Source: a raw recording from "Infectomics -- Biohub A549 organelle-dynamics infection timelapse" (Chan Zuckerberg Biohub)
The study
Live A549 human lung adenocarcinoma cells carrying a fluorescent organelle reporter and a viral-infection sensor were filmed on Mantis, a combined label-free and light-sheet fluorescence microscope. With this marker, fields were left uninfected or infected with dengue or Zika virus (MOI 5), to collect organelle dynamics during infection.

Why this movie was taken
It is one of 12 uninfected control fields (wells B1 and B4), here well B4, with no virus or vehicle added. It was not chosen for any event. Top panel: fluorescence, green = SEC61B (endoplasmic reticulum), magenta = mCherry viral-infection sensor. From general knowledge, not the record, such sensors are anchored in the endoplasmic reticulum and enter the nucleus once the viral protease cuts them. Bottom panel: label-free phase of the same field, one plane. 50 frames, 30 min apart, from 4 h to 28.5 h after the plate's other wells were infected (taking the archive's hours post perturbation as the first frame); 0.170 µm per pixel. Fluorescence is a projection that may not span the whole cell depth, shown at fixed contrast with gamma 0.7; the brightest parts can saturate. Bleaching, drift and focus are uncorrected. Fields of one well may overlap.

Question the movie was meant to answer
Without virus, how do the cells, their endoplasmic reticulum marker and the sensor's distribution look over about a day, and what, if anything, changes?

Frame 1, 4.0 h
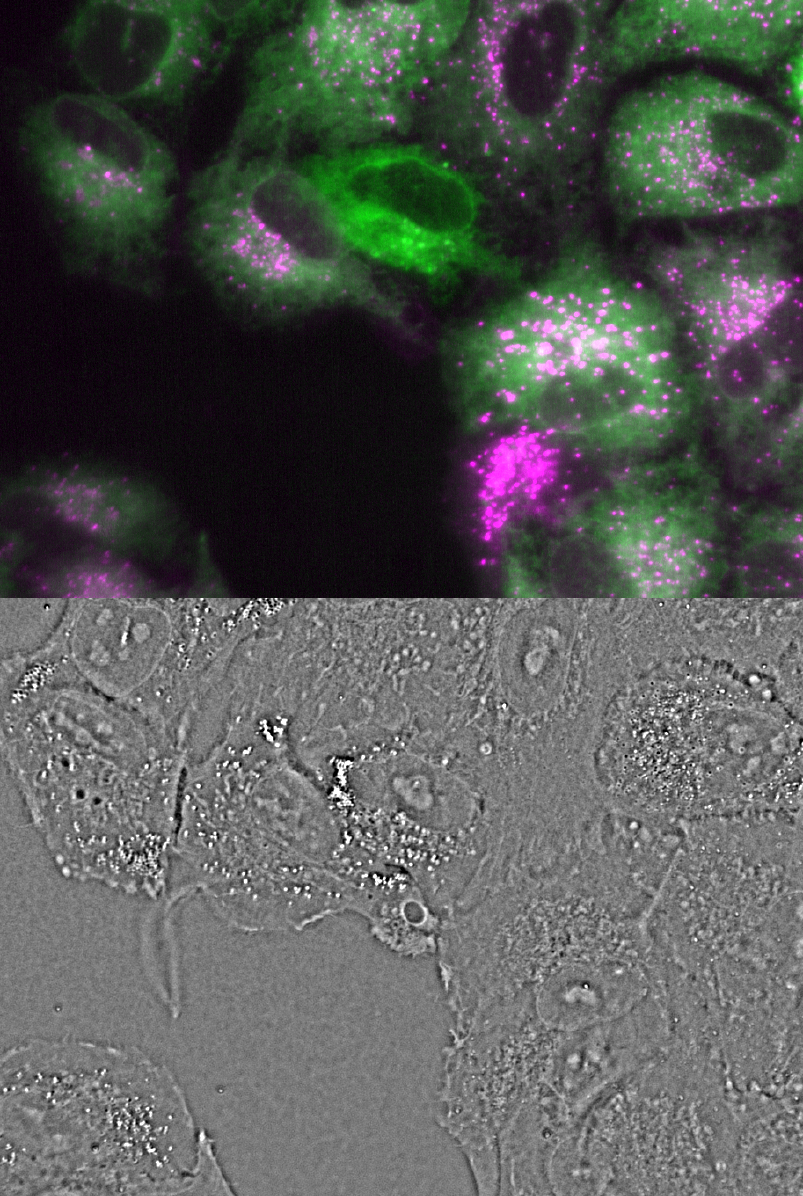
These A549 cells form a loose epithelial patch around a cell-free gap, and with no virus added they show the baseline against which infected wells are judged. SEC61B is a subunit of the channel through which new proteins enter the endoplasmic reticulum (ER); here it fills the cytoplasm, densest near the nucleus and thinning outward, and outlines the nuclear envelope in the brightest cell. The sensor is expected to stay on ER membrane until a viral protease frees its mCherry to enter the nucleus, as in a published flavivirus reporter (PMC9640912).

At this first time point nuclear mCherry is far below that of the puncta, as expected without protease, but it is not absent: sensor-expressing cells hold a faint nuclear level, while the brightest SEC61B cell, which has little sensor, holds almost none. Out-of-focus cytoplasm or a small soluble pool could explain it. Much of the sensor sits in perinuclear puncta rather than a reticular ER pattern. These are probably lysosomes or late endosomes, since mCherry resists acidic degradation in other cells, although aggregates are possible. Cells differ widely: a cell at the gap edge is packed with sensor puncta and has little SEC61B, probably reflecting unequal reporter expression.

Phase shows intact nuclei with prominent nucleoli, and refractile cytoplasmic granules, possibly lipid droplets or lamellar bodies. Cells bordering the gap are spread, with thin margins and processes. The test is whether low nuclear sensor, ER organisation and puncta hold for a day, and whether cells move or divide.

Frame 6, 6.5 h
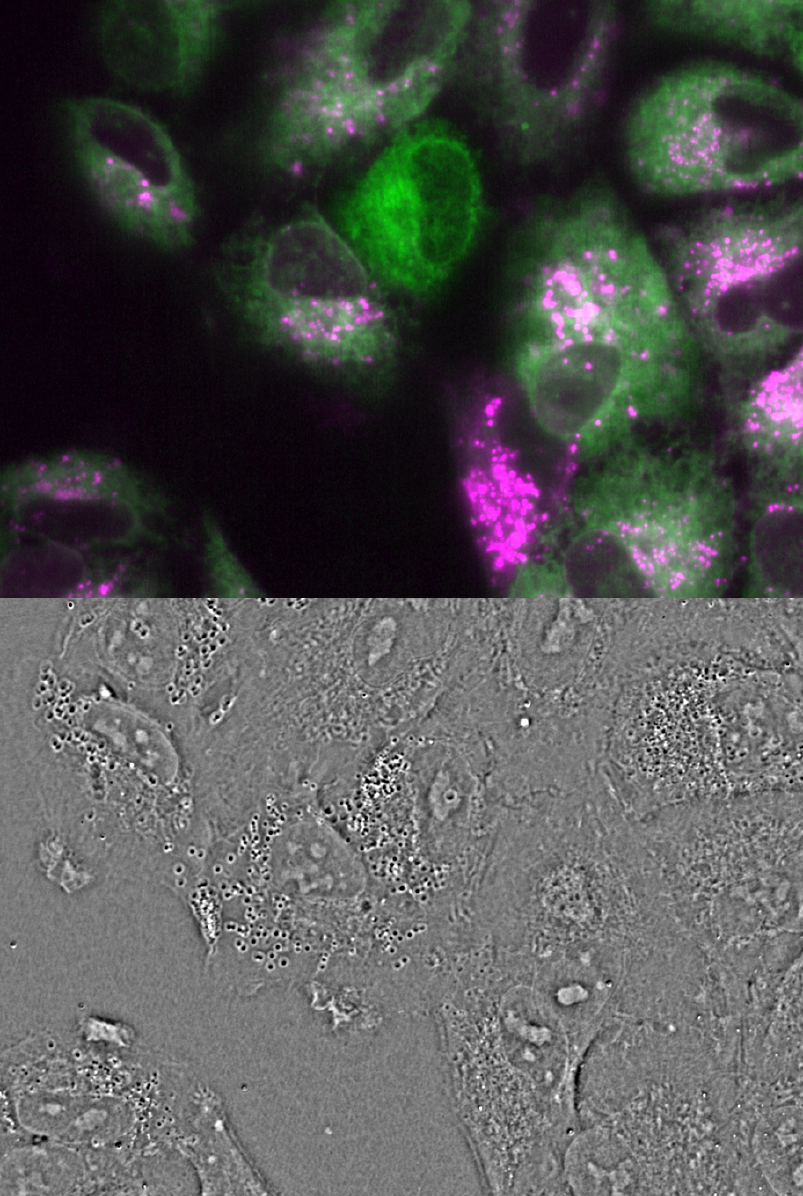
The cells are actively rearranging, with no virus-like sensor response: nuclei remain darker than the surrounding sensor puncta, and the faint haze over some is probably signal from cytoplasm above or below them. The brightest SEC61B cell shortens from an oblique spindle to a compact, rounded outline by about 5 h. Its nuclear envelope and nucleolus persist, so this is probably reduced spreading during movement rather than mitotic rounding.

In the cell just above the sensor-rich one, the nucleus turns and the scattered puncta gather into a tighter cluster beside it. Dynein-driven transport toward the centrosome, as known for late endosomes and lysosomes, could do this; so could simple crowding as the cell narrows. The sensor-rich cell meanwhile elongates along the gap. Edge cells extend and withdraw thin processes and end with ruffled margins, yet the gap remains open. The refractile granules' new ring-like look probably reflects focus rather than altered contents.

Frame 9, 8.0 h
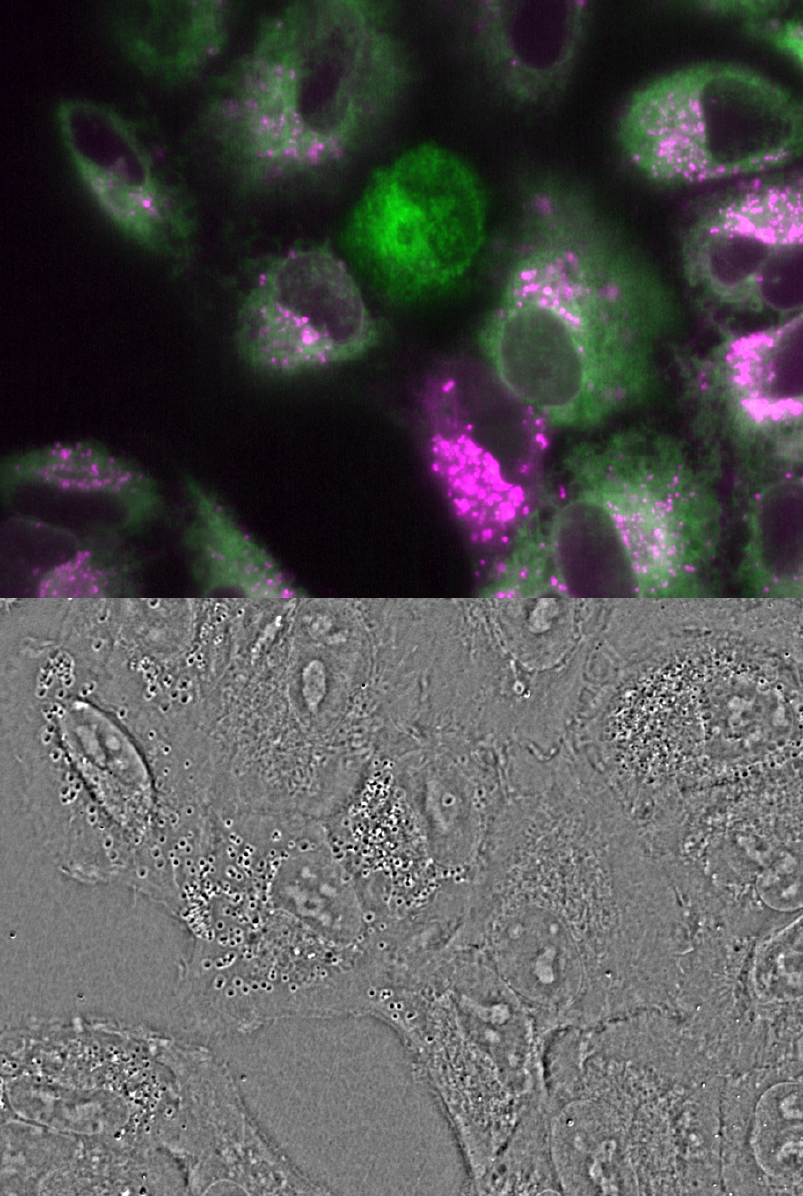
The cells bordering the gap are now invading it. The granule-rich cell replaces its folded, ruffling margin with a flat lamella by 7.5 h, and by 8 h this sheet appears to meet the cell across the gap, splitting the opening in two. Actin polymerisation probably drives the advance, with the ruffles being protrusions that failed to adhere; no division is visible, so spreading is doing the covering.

The lamella is almost empty of SEC61B, because it is very thin, has little ER or lies below the fluorescence section. The earlier rounding of the brightest SEC61B cell may therefore partly reflect a change of optical level rather than reduced spreading. SEC61B dims field-wide at 7 h and recovers, a focus shift rather than ER loss.

At 7 h the sensor cluster in the cell beside the sensor-rich one stays bright while its ER fades, suggesting that puncta pile up high beside the nucleus. Nuclei remain low in sensor, with no sign of protease activation.

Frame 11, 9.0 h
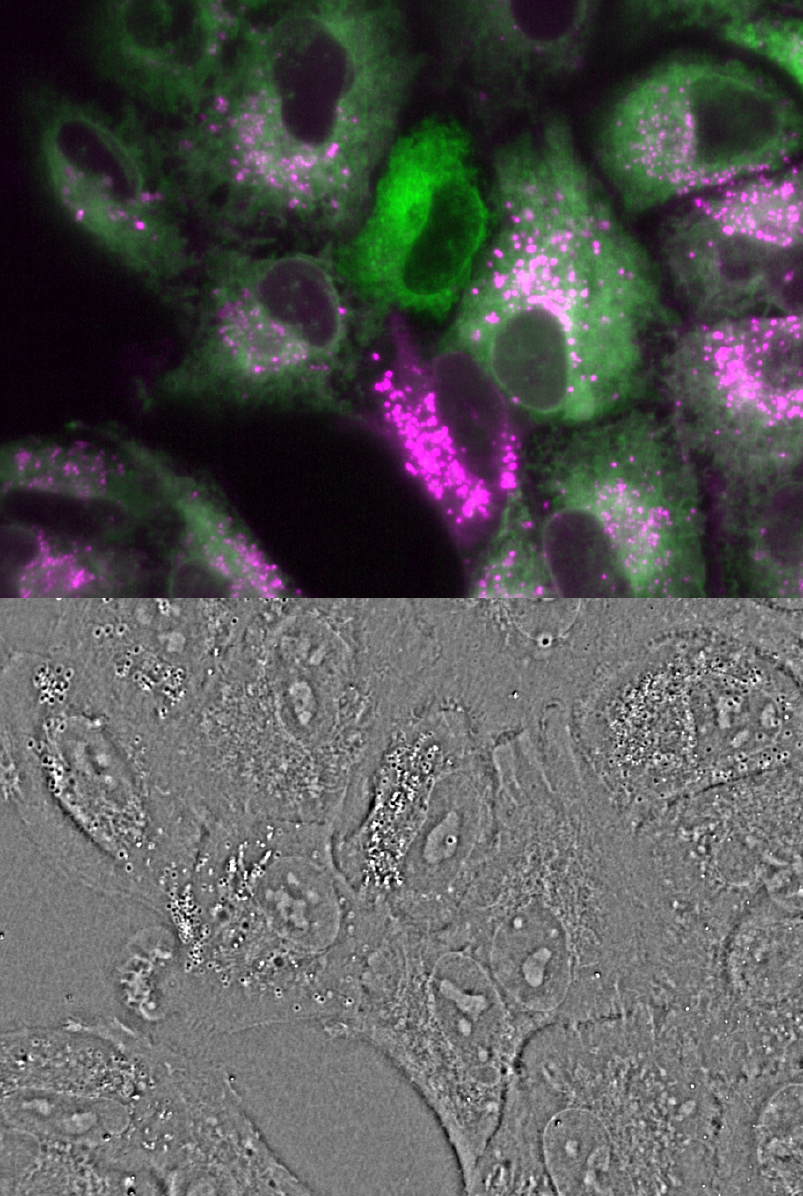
The cells keep remodelling their shape, and the brightest SEC61B cell shows it best: it changes from a compact outline back to an elongated one, while its granules, seen in phase, draw together into a column beside the nucleus. Since phase agrees, this is at least partly a real change of shape, probably traction or squeezing between neighbours.

Fine ER network also appears at the edges of many cells at once, including the base of the granule-rich cell's lamella, which points to a different optical level rather than new ER. In the cell beside the sensor-rich one, the puncta now spread well beyond the tight cluster as its SEC61B brightens, so the gathering noted earlier may have been partly a sectioning effect, weakening the case for transport.

The lamella still bridges the gap, but by 9 h it has a folded ruffle on its outer side, probably where protrusion has failed to adhere. Nuclei stay dark relative to the puncta, so nothing suggests sensor cleavage.

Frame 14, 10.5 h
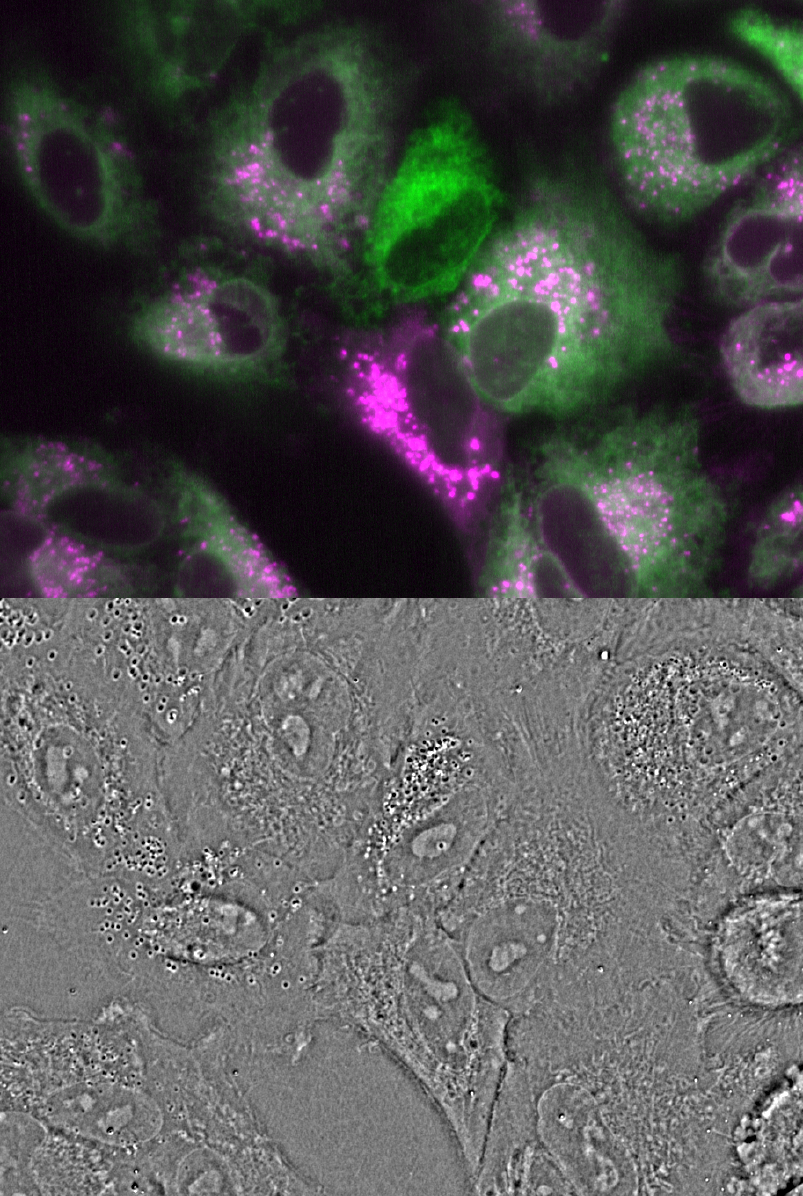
The main change is cell rounding at the field's edge: the cell packed with sensor puncta there, still spread at 10 h, is a compact ball by 10.5 h. Its puncta had formed a ring around the nucleus by 10 h. Phase now shows a thick, steep rim with fine fibres outside it, probably retraction fibres still attached to the substrate, and its SEC61B is drawn in to a smooth boundary. Entry into mitosis is the likeliest cause, with cortical actomyosin tension lifting the cell, but no chromosomes or spindle can be made out, so detachment or early death remains possible. A second cell, cut off at the nearby corner, also rounds. Fewer puncta in the first cell may simply mean that they now lie outside the fluorescence section.

The granule-rich cell loses its outer ruffle by 10 h, and its body and nucleus narrow, while the remaining gap stays open. Interphase nuclei still show no sensor accumulation.

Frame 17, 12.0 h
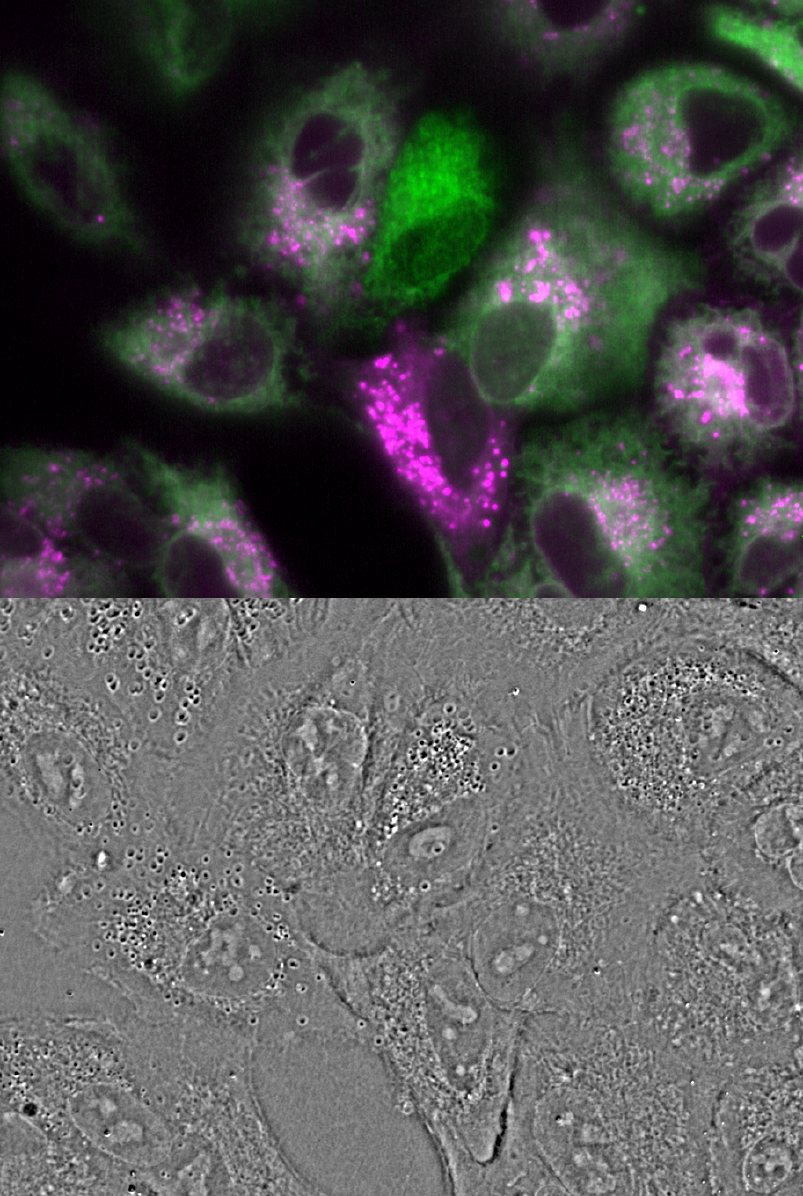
The cell that rounded at the field's edge spreads again by 11 h, and an intact nucleus is visible, which argues against lasting detachment or death and fits mitotic exit. Its SEC61B again outlines a nuclear envelope, by 11.5 h curved around a dense cluster of sensor puncta. Known early-G1 cells often fold their nucleus around the centrosome, where lysosomes gather, so this is a plausible daughter; its ER then reaches outward in fine radial extensions. The rounded corner cell flattens at the same time, but it already had its own nucleus at 9–9.5 h, before either cell rounded, so it is a separate cell and not the sister. No chromosome separation or furrow was captured in either, so transient rounding remains possible.

Elsewhere, the cell left of the brightest SEC61B cell narrows, and SEC61B-lined arcs cross its nucleus from 11 h while its nucleoli stay distinct. These are probably envelope folds, made as the nucleus is squeezed or as microtubules push on it. The granule-rich cell's nucleus widens again, so its earlier narrowing was reversible. The gap persists, and no interphase nucleus fills with sensor, even after this probable division.

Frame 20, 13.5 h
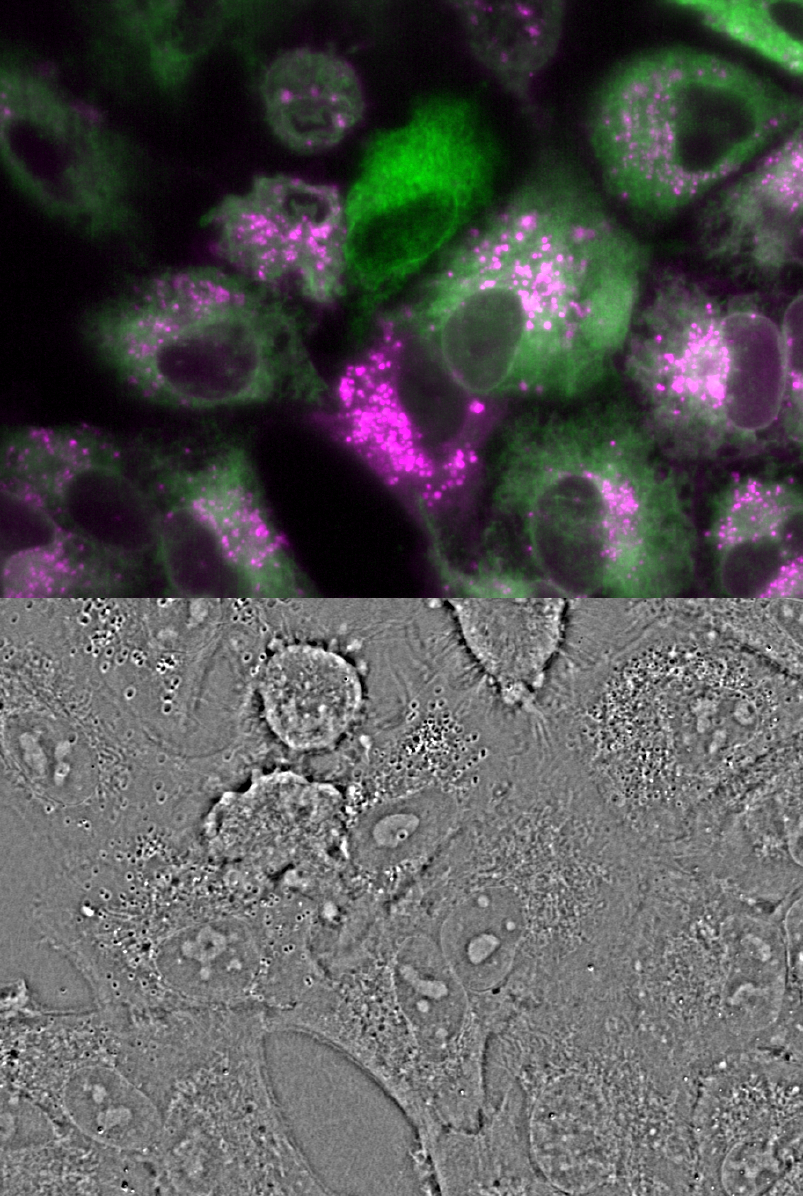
The cell left of the brightest SEC61B cell divides, the first division here with both products visible. By 13 h its nuclear outline is gone in phase and SEC61B runs across the former nuclear area, fitting envelope breakdown. By 13.5 h two rounded cells with retraction fibres occupy its place, each with a dark zone that excludes SEC61B, probably packed chromosomes. The split therefore took under 30 min, so anaphase and furrowing went unseen. The larger daughter is blebbed, as is common when cortical tension peaks in cytokinesis, and holds most of the sensor puncta, so partition looks unequal, though optical level could exaggerate this.

The arcs across this nucleus date from 11 h and its nucleoli were still distinct at 12.5 h, so the folding began before prophase. In the cell right of the sensor-rich one, parallel SEC61B lines enter the nucleus from the puncta side at 13 h and persist, fainter, at 13.5 h while the cell stays spread; microtubules pushing from the centrosome are a likely cause.

Another cell, at the top edge, is rounding by 13.5 h. The suspected earlier daughter now has a broad, smooth nucleus, fitting G1 re-expansion. Interphase nuclei remain low in sensor.

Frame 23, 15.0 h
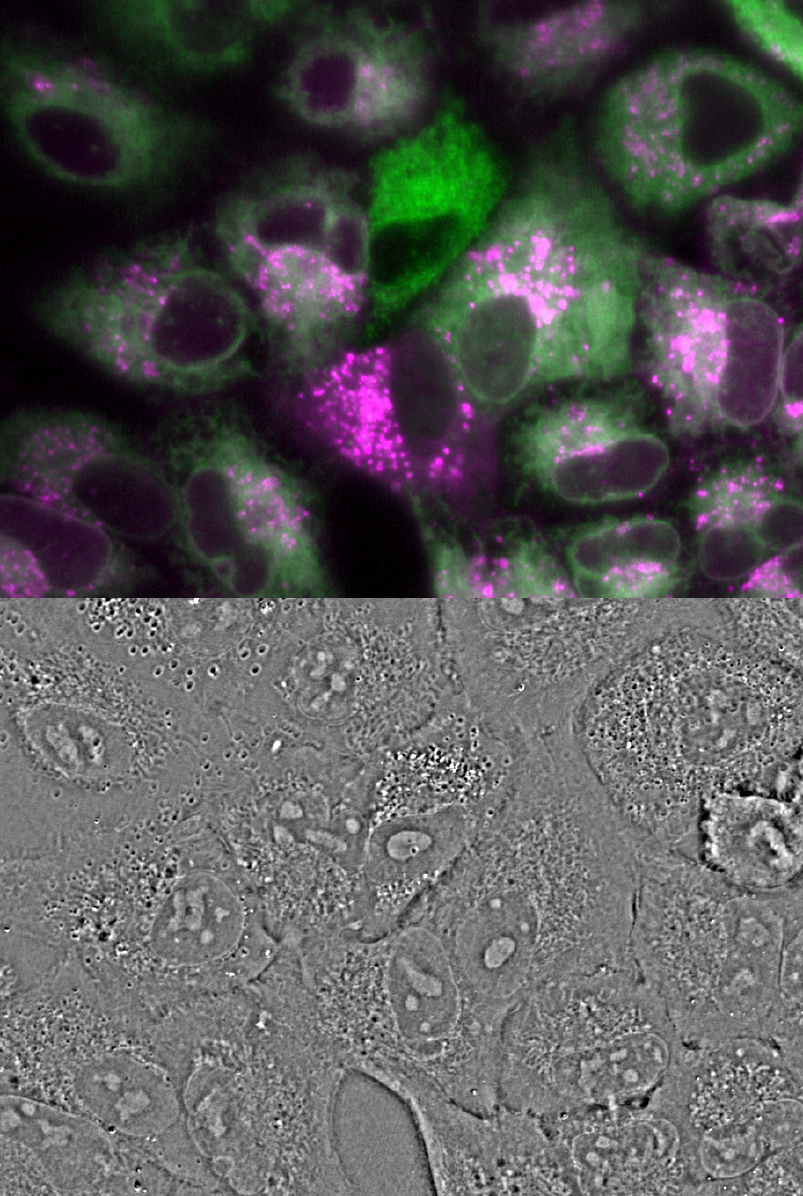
A second complete division is now visible, in the cell at the lower right of the sensor-rich one. It rounds by 14 h, SEC61B membranes surrounding a bar-shaped zone they cannot enter, probably condensed chromosomes near metaphase; it has split by 14.5 h, and both daughters have SEC61B-rimmed nuclei by 15 h. The SEC61B lines that crossed its nucleus at 13–13.5 h were therefore probably an early mitotic sign. A phase-bright rod spans the daughters' boundary at 15 h, probably the midbody. Their nuclei face each other and the sensor puncta sit on the far sides, as expected if puncta cluster around centrosomes at the former spindle poles. Both daughters inherit puncta.

The earlier daughters flatten and rebuild envelopes by 14 h; the puncta-rich one has a lobed or possibly divided nucleus by 15 h. The top-edge cell respreads. Another cell at the right edge is rounded by 14.5 h and, by 15 h, is smaller with a bar-like dense body in phase, probably chromosomes, so it is likely dividing too.

The gap narrows as bordering cells advance. Reformed nuclei stay far dimmer than the puncta, so envelope breakdown alone did not leave them filled with mCherry.

